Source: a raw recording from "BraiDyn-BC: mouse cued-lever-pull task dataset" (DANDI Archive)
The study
25 water-restricted, head-fixed mice learned over 15 sessions to pull a lever with the right forelimb within 1 s of a tone and hold it for water, while the dorsal cortex was imaged. The collection was made to relate cortex-wide activity to movement and to behavioural change during learning.

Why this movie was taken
It is one of many sessions, an excerpt not chosen for its content. Awake female VGluT1-Cre::Ai162 mouse, 120 days old, training day 8. GCaMP6s in excitatory neurons, seen through the intact skull, reports population calcium activity, not single cells. Left panel: blue-excited fluorescence, fixed contrast. Right panel: blue minus violet-excited dF/F, against each pixel's 25th percentile in the clip, -5.4% (black) to +19.4% (white); some vessel signal may remain. Olfactory bulbs top, visual cortex bottom, left hemisphere left. 199 frames, about 0.3 s apart (9 raw frames averaged), 0-59.4 s; spatial scale not recorded. Tones (0.2 s): 3.9 s (successful pull, water 4.7 s), 34.6 and 40.9 s (missed). Lever pulls: 4.6-6.8, 7.6-8.6, 12.5-13.0, 15.9-16.7, 17.1, 21.5-21.7, 24.8-25.4, 29.4-29.9, 36.2-36.7, 45.7-46.4, 50.2-50.7, 52.5, 56.4-56.8 s; lick contacts accompany most.

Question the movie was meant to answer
Does activity across the dorsal cortex change around tones, lever pulls, licking and water, and if so where and when?

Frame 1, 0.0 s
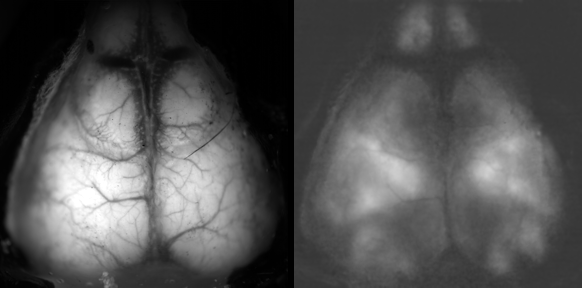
The mouse's dorsal cortex is already active before the first tone, with no lever pull listed yet. Through the intact skull we see both hemispheres, from secondary and primary motor cortex in front, through somatosensory cortex, to retrosplenial cortex at the midline and visual cortex behind, with the olfactory bulbs ahead. Excitatory neurons carry GCaMP6s, which brightens when spiking and synaptic input raise calcium. Each pixel pools many cells and their processes, and the indicator's slow decay blends roughly the last second of activity.

In such a task, sound, forelimb command, touch feedback, licking and reward engage different areas linked by corticocortical, callosal and thalamic loops. The experiment asks which areas change around each event, on a day when the mouse is only partway through training.

Now calcium is highest in a broad, bilateral band over what is probably limb, trunk and whisker somatosensory cortex, with weaker patches in posterolateral, likely visual, cortex and in the bulbs. Medial frontal and retrosplenial cortex are comparatively low. The near-mirror pattern fits callosal coupling or shared input. Whisking, sniffing or postural movement could drive it, as could spontaneous activity; the frame cannot separate them. Because the baseline is each pixel's own, brightness means elevated activity, not a naturally brighter area.

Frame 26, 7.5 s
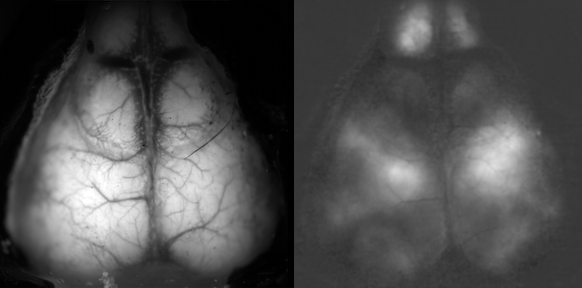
The cortex switches from a patchy resting state to broad engagement around the rewarded pull, then narrows to somatosensory areas. Before the tone, the limb and trunk band fades, leaving right lateral somatosensory and posterolateral, likely visual, cortex most active by 3.6 s; that pattern cannot be tone-evoked. Retrosplenial and medial frontal cortex are also climbing before the tone and peak around 4.2 s, ahead of the pull, so this midline rise is not simply a tone response either and may reflect alerting or preparation. Anterolateral frontal cortex joins only with the pull, and by 5.1 s calcium is raised across both hemispheres. Movement, reward and arousal probably recruit it together, and GCaMP6s is too slow to separate them here. The bright midline strip overlies the sagittal sinus, so it is probably vascular or motion residue.

At 7.5 s, 0.7 s after release, frontal and visual cortex have quieted while probable limb and trunk cortex stays strongly active, more widely on the right. A right-forelimb pull alone should favour the left hemisphere, so posture, the other limbs or licking probably contribute. The olfactory bulbs, at baseline just before the pull, are now strongly active, perhaps with sniffing.

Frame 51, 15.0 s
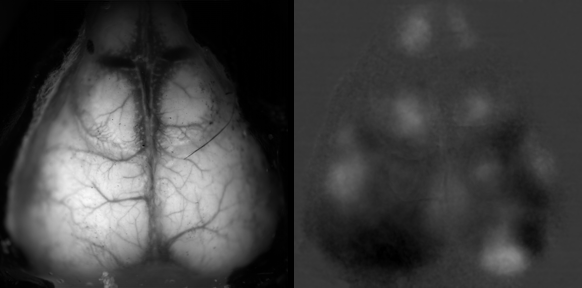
The cortex alternates between a somatosensory pattern that follows pulls and a different pattern between them, with no tone in this interval. As the second pull ends at 8.7 s, probable limb and trunk cortex is strongly active on both sides and activity extends into frontal and lateral cortex; limb signal has fallen by almost half at 9.9 s and reaches a brief, widespread low around 10.5 s.

At 11.4 s, with no pull under way, those limb areas fall below baseline, while medial frontal and retrosplenial cortex rise and posterolateral, likely visual, cortex becomes strongly active, most on the right. The body-movement sensor is at its lowest of the clip from 10 to 12 s, so this is a quiet-wake pattern, whether spontaneous or early preparation. Just after pull onset, at 12.6 s, activity is widespread but limb cortex still lags; its bilateral band returns by 13.8 s, supporting a link to movement or its sensory feedback.

By 15.0 s, before the next pull, that band has collapsed into frontal, left lateral somatosensory and right visual patches, while left posterior cortex dips below baseline. Such patchiness suggests spontaneous quiet-wake activity, though imperfect haemodynamic correction could deepen the dips.

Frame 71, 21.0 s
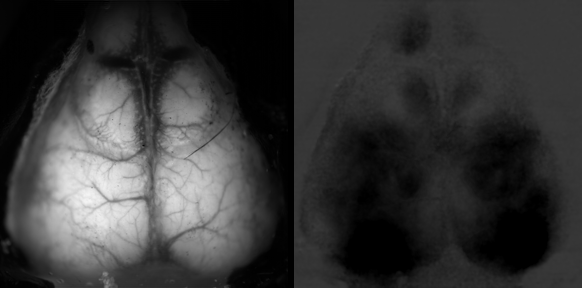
The cortex runs another movement-linked cycle, breaks into a brief visual surge, then falls into its deepest trough so far, with no tone in this interval. The frontal and visual patches have dissolved by pull onset at 15.9 s, leaving slight retrosplenial activity. Limb cortex leads this time: its right band rises by 16.2 s, and by 17.1 s, after the long pull and at the brief one, both limb bands are strongest while frontal and visual cortex are only moderately raised. Limb cortex and the olfactory bulbs stay high around 17.7–18.0 s, then fade. This sequence without a tone fits movement and sensory feedback, perhaps with licking and sniffing.

At 19.2–19.5 s, with no pull, visual cortex surges to about 9% on both sides and retrosplenial cortex follows. No visual stimulus is listed, so a spontaneous or arousal-linked event is likely. It is almost gone by 20.1 s, and by 20.7–21.0 s visual cortex is far below baseline on both sides, with somatosensory and medial frontal cortex also low. A shared quiet phase is likely, but the dip follows the visual surge by about a second, when delayed blood-volume change could deepen it. Low frontal activity 0.5 s before the next pull weakens my earlier suggestion of preparation.

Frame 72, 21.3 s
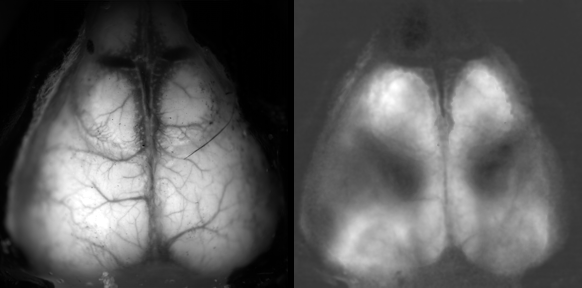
Excitatory populations across most of the dorsal cortex switch on together within about 0.3 s, ending the quiet phase around the start of the pull listed at 21.5 s. Calcium climbs most in frontal motor cortex, somewhat more strongly on the left, and in posterior, likely visual, cortex, also more on the left; the medial frontal-to-retrosplenial strip rises on both sides. Probable limb and trunk cortex only recovers to about baseline, and the left bulb stays low.

The left frontal bias fits a right-forelimb command, while sensory feedback may not yet have built up in limb cortex, as at 12.6 s. Such breadth also suggests an arousal surge or a rebound from the shared trough. So steep a rise, visible in raw fluorescence too, favours calcium over slow blood-volume change.

My last note dismissed preparation too readily: it could begin within the final 0.5 s, although frame averaging and lever-detection delay prevent separating preparation from movement onset.

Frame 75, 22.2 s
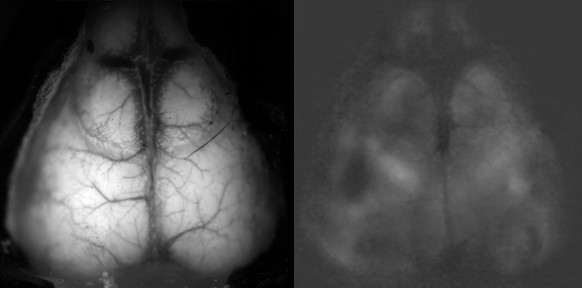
The cortex-wide surge ends within about half a second of the brief pull, and activity narrows to probable limb somatosensory cortex. Frontal and visual populations stay high at 21.6 s, with limb cortex filling in slightly; calcium then roughly halves by 21.9 s, leaving a modest, nearly uniform signal, and approaches baseline by 22.2 s. As it does, an oblique band in left limb and trunk cortex keeps rising and stands out by 22.2 s, 0.5 s after release. The right side has only a fainter, diffuse counterpart and a small posterolateral focus.

This delayed, left-biased band fits touch and proprioceptive feedback from the right forelimb, supporting the earlier suggestion that feedback lags the frontal surge. Left lateral, probably whisker, cortex falls back to about baseline between these active areas. The bulbs recover slightly, possibly with sniffing.

Left anterolateral frontal signal falls from about 15% to 8% in 0.3 s. Indicators with GCaMP6s-like decay take around 0.6 s to halve in mouse cortex [PMC4846379], so excitatory firing probably stopped abruptly; blood-volume absorption may steepen the fall.

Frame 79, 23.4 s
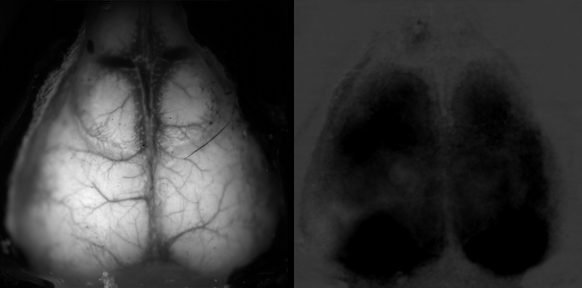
Excitatory populations across the dorsal cortex fall into a second shared quiet phase, broader and probably deeper than the one at 21.0 s, and the shutdown is staggered. Left limb cortex is already just past its 22.2 s peak at 22.5 s, but it still stands out because its right counterpart fades faster. Visual cortex meanwhile drops, going far below baseline on both sides by 22.8 s. Frontal motor cortex follows, earlier and more deeply on the left, and by 23.4 s nearly all of both hemispheres is low. The left limb focus fades last, shrinking in place, which fits lingering sensory feedback plus slow GCaMP6s decay.

Frontal and visual areas, which led the surge, now dip deepest. Recurrent inhibition or a slow quiet-wake oscillation could silence them, but the areas surged 1–2 s ago, when delayed blood-volume increase is expected, so incomplete haemodynamic correction may exaggerate the depth. Left lateral cortex shows no recovery of its own and joins the decline from 23.1 s. The bulbs also fade after a small rise.

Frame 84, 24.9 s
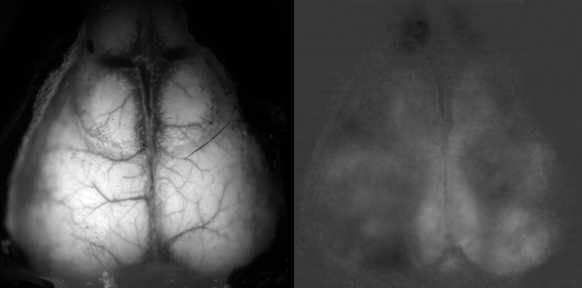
Excitatory populations leave the quiet phase in a staggered order, led by the midline network about a second before the pull listed at 24.8 s. Frontal cortex is back near baseline by 23.7 s, and by 24.0 s medial frontal and retrosplenial cortex are raised on both sides, while limb and lateral somatosensory cortex stay low. A small focus at the posterior edge of right visual cortex also appears at 24.0 s, then activity extends across right visual cortex by 24.9 s; left visual cortex lags.

This resembles the pattern at 11.4 s, also about 1 s before an untoned pull, so preparation or rising arousal is possible. The pull at 21.5 s lacked it, however, and a spontaneous rebound would fit too. Around pull onset, lateral somatosensory cortex fills in, probably with movement or whisking, while right limb cortex still trails. The bulbs dip as cortex recovers, so they are not simply following a global signal. The rapid frontal recovery makes a purely vascular trough less likely.

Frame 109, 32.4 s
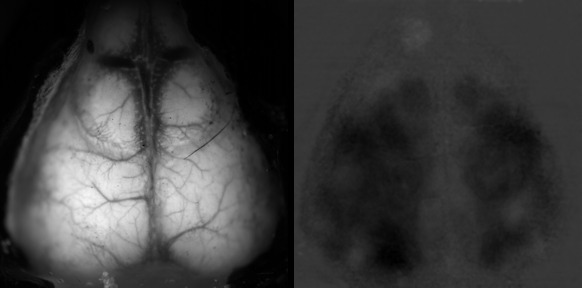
The cortex runs two more pull cycles, with a strong visual surge between them. At 26.1 s, 0.7 s after release, limb somatosensory cortex is strongly active on both sides. Calcium then falls widely, leaving fading limb patches and a bright posterior edge of visual cortex at 27.3 s. This becomes a bilateral surge: by 27.9–28.2 s visual cortex reaches about 13% on both sides while limb cortex sits at or below baseline. No visual stimulus or pull is listed, so this is probably spontaneous or arousal-linked.

Activity then passes to the midline. Retrosplenial and medial frontal cortex peak at 28.5 s, and by 28.8 s they remain raised while lateral somatosensory and visual cortex are low, 0.6 s before the next pull. This third occurrence strengthens, without proving, a link to preparation or arousal. Limb cortex rises with the pull, peaks around 30.6 s and outlasts frontal activity, fitting sensory feedback. Visual cortex falls first and deepest, by 31.5–31.8 s, before broad quiet at 32.4 s.

The bulbs are low with the midline pattern and high with limb activity, perhaps through sniffing tied to movement and licking. The bilateral limb responses show that the left bias at 22.2 s is not a consistent forelimb signature.

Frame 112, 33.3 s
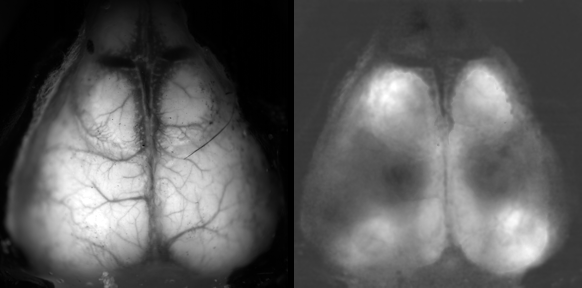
Excitatory populations leave the quiet phase from back to front, with no pull listed until 36.2 s and the next tone still 1.3 s away. Likely visual cortex switches on within 0.3 s, more strongly and widely on the right, together with a weaker retrosplenial rise, while limb and lateral somatosensory cortex stay below baseline. Small frontal patches appear on both sides by 33.0 s; by 33.3 s frontal motor cortex surges bilaterally, slightly more on the left, and the midline strip strengthens. Limb cortex only returns to about baseline, and the bulbs dip.

Activity skips limb cortex, so this looks less like a wave sweeping across the surface than successive recruitment of linked visual, retrosplenial and frontal areas, probably through corticocortical or thalamic loops. A spontaneous rebound, arousal, or unlisted whisking or eye movement could drive it.

The pattern resembles 21.3 s but lacks a registered pull, so I leaned too heavily on a forelimb command to explain that left frontal bias.

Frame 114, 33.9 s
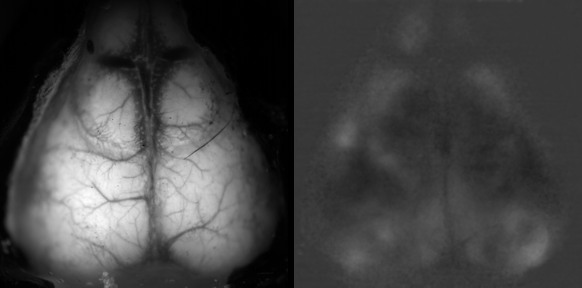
Excitatory populations shut down across most of the dorsal cortex within about 0.6 s, ending the surge without a listed pull and leaving the cortex mostly quiet 0.7 s before the next tone. At 33.6 s frontal and visual calcium is already falling while limb cortex fills in slightly; by 33.9 s medial frontal, limb and left lateral somatosensory cortex are at or below baseline. Weak activity persists along the anterolateral frontal margins, in visual cortex (mainly the right lateral edge) and in a faint oblique band in left limb cortex. A small left anterolateral focus, perhaps orofacial or whisker cortex, stands out, and the left bulb rises, so facial movement or sniffing is possible.

This closely repeats the collapse at 21.9 s, suggesting a network-wide burst ended by recurrent inhibition or thalamic withdrawal; haemodynamic correction may steepen it. Because a faint left oblique band appears here without a registered pull, my forelimb-feedback reading at 22.2 s is weakened, though unlisted movement remains possible.

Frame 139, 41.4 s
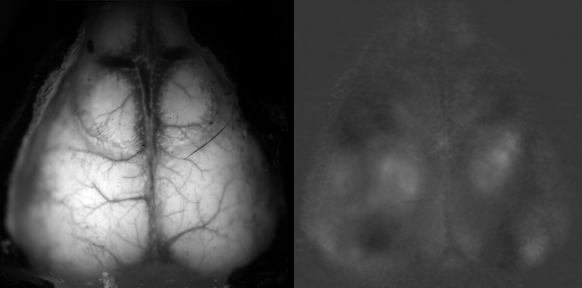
The cortex responds differently to the two missed tones, so no consistent tone signature emerges. Around the first, anterolateral frontal cortex switches on bilaterally in the same 0.3 s as the tone (34.5 s), almost too early for GCaMP6s to report a tone response. Visual cortex then surges at 34.8 s, to about 17% on the left, and by 35.1 s frontal, medial and visual cortex are active together while limb cortex stays near baseline. Sound or alerting may contribute, but a similar surge at 33.3 s preceded the tone. At 35.7 s visual cortex drops below baseline as frontal cortex peaks again, 0.5 s before the next pull.

That pull, at 36.2 s, comes too late for reward, yet limb cortex joins by 36.3 s, most strongly on the right, and remains active with the bulbs at 37.8 s before a widespread low at 38.7–39.0 s. Water is therefore not needed for this sequence.

With no listed pull, frontal and midline cortex surge again at 39.3 s, and by 39.9–40.2 s activity fills the posterior half of the cortex, left limb area and bulbs as anterolateral frontal cortex falls. Body movement is below average then, so limb cortex can activate modestly without a large movement. At 41.4 s, 0.5 s after the second tone, only modest limb patches and a right posterolateral focus stand out.

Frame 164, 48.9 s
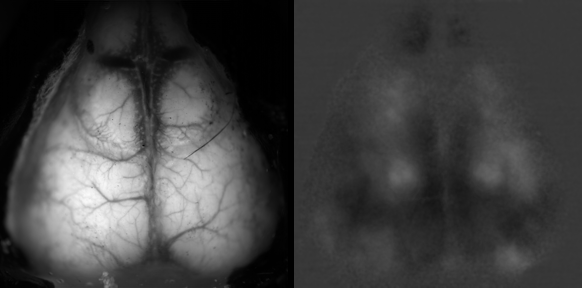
Excitatory activity moves from anterolateral frontal cortex to visual cortex, then runs another midline-to-limb sequence around the 45.7 s pull. At 42.6 s, 1.7 s after the missed tone and with no pull or lick contact, anterolateral frontal cortex is strongly active on both sides. In other mice, tongue-jaw motor cortex lies about 2.6 mm lateral and 1.8 mm anterior to bregma and takes part in licking and small preparatory jaw movements [PMC6859494]. Jaw movement short of a lick, a late response to the tone, or spontaneous activity could therefore explain it. Frontal cortex quiets by 43.8 s as posterolateral, likely visual, cortex rises, most on the right. By 44.1–44.4 s both visual cortices are among the most active of the clip, with no visual stimulus listed.

At 45.0 s, 0.7 s before the pull, frontal and retrosplenial cortex are high around two limb-cortex islands that stay near baseline. Body movement is low at this stage. Those same sites become strongest just after release, at 46.5–46.8 s, which again fits preparation or arousal giving way to movement feedback.

By 48.9 s posterior and retrosplenial cortex are in a trough while small limb foci persist. The bulbs are near baseline at the limb peak, high at 47.4–47.7 s and low again by 48.9 s: they follow limb cortex with a lag rather than switching on with it.

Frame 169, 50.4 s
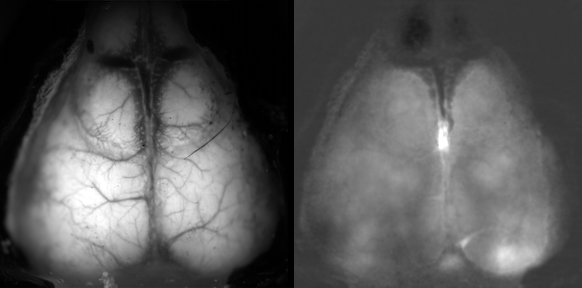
The cortex leaves the trough from back to front over about a second, then fills in around the pull at 50.2 s. Limb foci fade first. A right posterolateral, likely visual, focus strengthens by 49.2 s and persists, and at 49.5 s left lateral somatosensory and retrosplenial cortex join it as limb cortex drops to or below baseline. Anterolateral frontal cortex switches on bilaterally at 49.8 s, 0.4 s before the pull, and by 50.1 s activity extends medially and meets the retrosplenial strip.

At 50.4 s, during the pull, limb cortex has risen to join a nearly uniform response while frontal calcium eases. Movement feedback or arousal could end the limb suppression, which probably reflects inhibition or withdrawn thalamic drive. Frontal lead again fits preparation, but the similar surge at 33.3 s had no imminent pull, so it is not specific.

The bulbs stay low, the left more so. The intense midline patch over the sinus appears with the pull, so it is probably vascular or motion residue.

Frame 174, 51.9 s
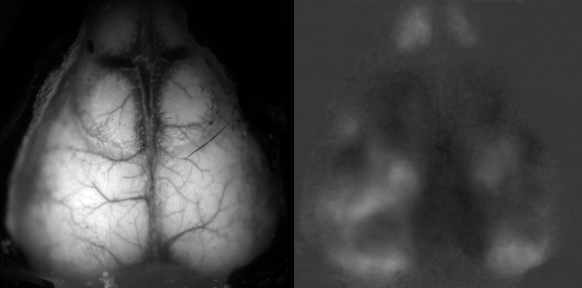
The cortex narrows from the broad pull response to limb and visual areas, then slips into a midline-centred quiet phase. As the lever is released at 50.7 s, limb somatosensory cortex rises on both sides and peaks around 51.0 s, while frontal activity falls to about baseline by 51.3 s and below it by 51.9 s. Limb cortex outlasting frontal again fits sensory feedback, helped by slow GCaMP6s decay. The left limb focus persists more strongly, with an arm reaching posterolaterally, while neighbouring, probably whisker, cortex dips.

Right posterolateral, likely visual, cortex stays active throughout and spreads until about 51.3 s, so its drive seems partly independent of the pull. The bulbs climb as cortex declines, perhaps with sniffing.

Retrosplenial and medial frontal cortex are low 0.6 s before the next pull, so midline activation does not precede every pull at that lead. The bright midline patch largely vanishes within 0.3 s, favouring motion over slow vascular change.

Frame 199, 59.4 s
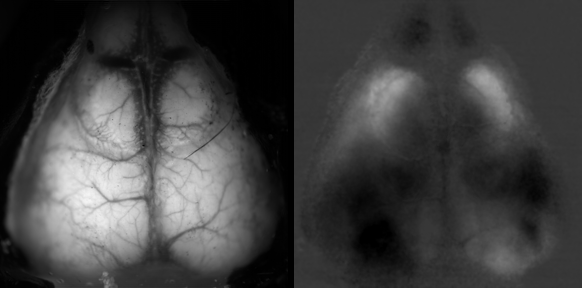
The cortex runs two more movement-linked cycles with no tone, then moves from visual to anterolateral frontal activity. At the very brief 52.5 s pull, retrosplenial and medial frontal cortex rise together, but by 53.1 s limb cortex shows only weak patches. This pull has no listed lick contact and little body movement, so the limb response may scale with how much the mouse moves.

By 54.3 s frontal motor and retrosplenial cortex are high around limb islands at or below baseline, 2.1 s before the next pull. Visual cortex then surges at 55.2 s as frontal activity weakens. Frontal cortex is low at 55.8 s but jumps again at 56.1 s, within 0.3 s of the 56.4 s pull, with visual cortex below baseline. The earlier surge looks like a recurring network state; the later one is timed so that preparation or movement onset remains possible.

By 57.0 s, just after release, both limb areas are active, the left as a clear oblique band, fitting feedback, and posterior visual cortex is also strong. Visual cortex dominates at 58.2 s as frontal cortex dips, then frontal, midline and visual cortex surge together at 58.5 s without a pull. By 59.4 s anterolateral frontal cortex is strongly active bilaterally while somatosensory and left visual cortex are low. Right visual cortex stays partly active despite a similar earlier surge, which argues against a purely vascular dip. This frontal pattern resembles 42.6 s but lacks a tone or lick contact, weakening a late-tone explanation.

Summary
Excitatory neurons across the mouse's dorsal cortex switch between a few recurring patterns, mostly mirrored across hemispheres, probably through callosal and thalamocortical loops. In one, limb and trunk somatosensory cortex dominates (0.0, 7.5, 26.1, 46.5 s). It tracks body movement closely (rank correlation with the load sensor about 0.8), which fits sensory feedback. In another, frontal motor, retrosplenial and often visual cortex surge while limb cortex stays near or below baseline (21.3, 33.3, 35.1, 45.0, 54.3 s). Visual cortex also surges on its own or first (19.5, 28.2, 44.1, 55.2 s), and anterolateral frontal cortex can activate almost alone (34.5, 42.6, 59.4 s). Frontal, retrosplenial and visual activity shows no clear relation to body movement. Between these, much of the cortex falls below baseline (21.0, 23.4, 32.4, 39.0 s).

Many pulls run from a midline or frontal pattern, sometimes after a visual surge, into a limb response and then quiet. The rewarded pull recruits the cortex broadly by 5.1 s, but similar sequences occur without water. In a resting recording of the same mouse, frontal–visual surges and isolated anterolateral frontal activity appear during 50 s with no tone, pull or lick listed, so these patterns do not need the task. Cortical state therefore probably shapes activity alongside movement.

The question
Yes for pulls, no clear answer for tones or water. Averaged over 12 pulls, limb cortex is low just before onset (about 1%) and peaks about 1.2 s after it (about 10%). Medial frontal and retrosplenial cortex peak around onset (about 5%), and visual cortex tends to peak about 1.2 s earlier, though not before every pull. The bulbs follow limb cortex by about half a second. None of this is invariable: the surges at 33.3 and 39.3 s had no listed pull, and the 52.5 s pull, without lick contact, left a weak limb response. The two missed tones were followed by a surge that began with the tone (34.5–35.1 s) and by modest limb patches (41.4 s), so no consistent tone response appears. One rewarded trial cannot separate water from movement, and licking accompanies most pulls.

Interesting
1. Limb cortex stays low while its surroundings surge (21.3, 35.1, 45.0, 54.3 s), then often activates. This could mean inhibition or withheld thalamic drive before feedback arrives, or simply that the mouse is still. The pattern is clear; the mechanism is a guess. Test it with interneuron and thalamic-axon imaging, and by silencing either input.

2. A frontal–visual surge at 33.3 s collapsed within about 0.6 s, much like the one around the 21.5 s pull. A shared network burst may occur with or without pulling. Similar bursts at rest make me fairly sure, though small facial movements and imperfect haemodynamic correction remain. Test with face and body video, pupil tracking, and GFP-control mice.

3. The olfactory bulbs lag limb cortex and change partly independently of the rest of cortex, rising as it declines (51.9 s) or dipping as it recovers (24.9 s). In other work, mitral and tufted cell activity in awake mice is tightly tied to sniffing [PMC3610170], so sniffing is plausible. I am fairly sure of the dissociation, not its cause. Test with simultaneous respiration recording and naris occlusion.

